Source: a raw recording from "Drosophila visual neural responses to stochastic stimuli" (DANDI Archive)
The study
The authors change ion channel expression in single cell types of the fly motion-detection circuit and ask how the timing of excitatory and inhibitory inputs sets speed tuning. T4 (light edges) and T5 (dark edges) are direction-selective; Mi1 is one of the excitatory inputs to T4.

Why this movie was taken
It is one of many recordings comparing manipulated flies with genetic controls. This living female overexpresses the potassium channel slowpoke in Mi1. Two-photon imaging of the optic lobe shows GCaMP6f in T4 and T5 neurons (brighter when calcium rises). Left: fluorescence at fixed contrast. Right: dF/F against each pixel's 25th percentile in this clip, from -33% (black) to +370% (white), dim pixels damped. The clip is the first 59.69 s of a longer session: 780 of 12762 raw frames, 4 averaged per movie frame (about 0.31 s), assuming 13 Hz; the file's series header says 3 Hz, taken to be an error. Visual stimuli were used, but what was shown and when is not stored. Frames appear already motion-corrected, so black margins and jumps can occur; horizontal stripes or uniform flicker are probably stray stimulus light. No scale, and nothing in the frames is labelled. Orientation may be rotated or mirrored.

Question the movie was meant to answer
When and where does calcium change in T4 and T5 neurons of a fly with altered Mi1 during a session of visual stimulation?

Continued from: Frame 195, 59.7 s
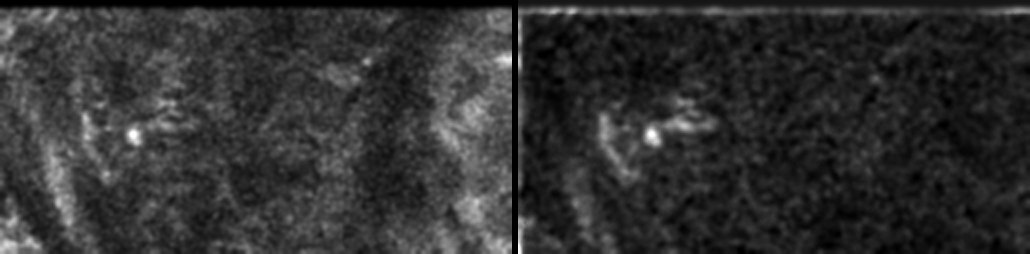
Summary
T4 and T5 neurons compare visual inputs that differ in position and timing, and they raise calcium when motion excites them. In T4, Mi1 supplies part of the fast excitation; extra slowpoke probably shortens it. In this movie most of the neuropil stayed near resting calcium, interrupted by five brief spreads, each passing through successive processes as an edge crossing retinotopic columns would cause. Early patches (0.3–4 s) were mixed with tissue movement. The first spread ran from 10.5 to 12.9 s and the second, in the same direction, from 23.1 to 24.9 s. The third (33.5–35.7 s) and fourth (45.8–47.1 s) ran the opposite way, and a fifth, in the first direction again, was under way at 58.8–59.7 s. The two directions mainly excited two adjacent strips of neuropil. Each completed spread crossed the field in about one to two seconds, and calcium then returned to baseline.

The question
The movie answers the question partly. Calcium rose in small groups of processes in the broad neuropil at the five times above, nearer the far-edge band for the first, second and fifth spreads and nearer the gap for the third and fourth. The band itself responded in the first, third and fifth spreads. The 12.3, 24.3 and 34.5 s frames show such responses, whereas 6.8 and 44.3 s show rest. The bright region beyond the gap, probably cell bodies, gave no convincing response. Band rises between spreads, including 52.3 s, are probably movement. Two genetic controls and two other slowpoke flies responded at nearly the same times, so the schedule comes from the stimulus. What was shown, and any effect of slowpoke, still need the stimulus record and many flies.

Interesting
1. Opposite sweeps excite adjacent strips. Lobula plate layers with opposite preferred directions lie side by side [PMC7069908], so these are probably two such layers; confidence is fairly high. Which pair is unknown. Test: show gratings in four directions.

2. The band responds to the first, third and fifth spreads, not the second and fourth; the first four passages alternate the same way in both controls. It is probably T4 dendrites, with bright edges on odd passages and dark edges, carried by T5, on even ones. Its lag behind the neuropil is best explained by a map offset. Confidence is moderate to high. Test: label T4 and T5 separately and present edges of known contrast.

3. The strongest dF/F in the probable bright-edge passages was lower in three slowpoke flies than in two controls. Weaker Mi1 drive to T4 could cause this, but imaging plane and baseline differ and dark-edge responses also tended to be lower; confidence is low. Test: compare all flies, with matched planes and several edge speeds.

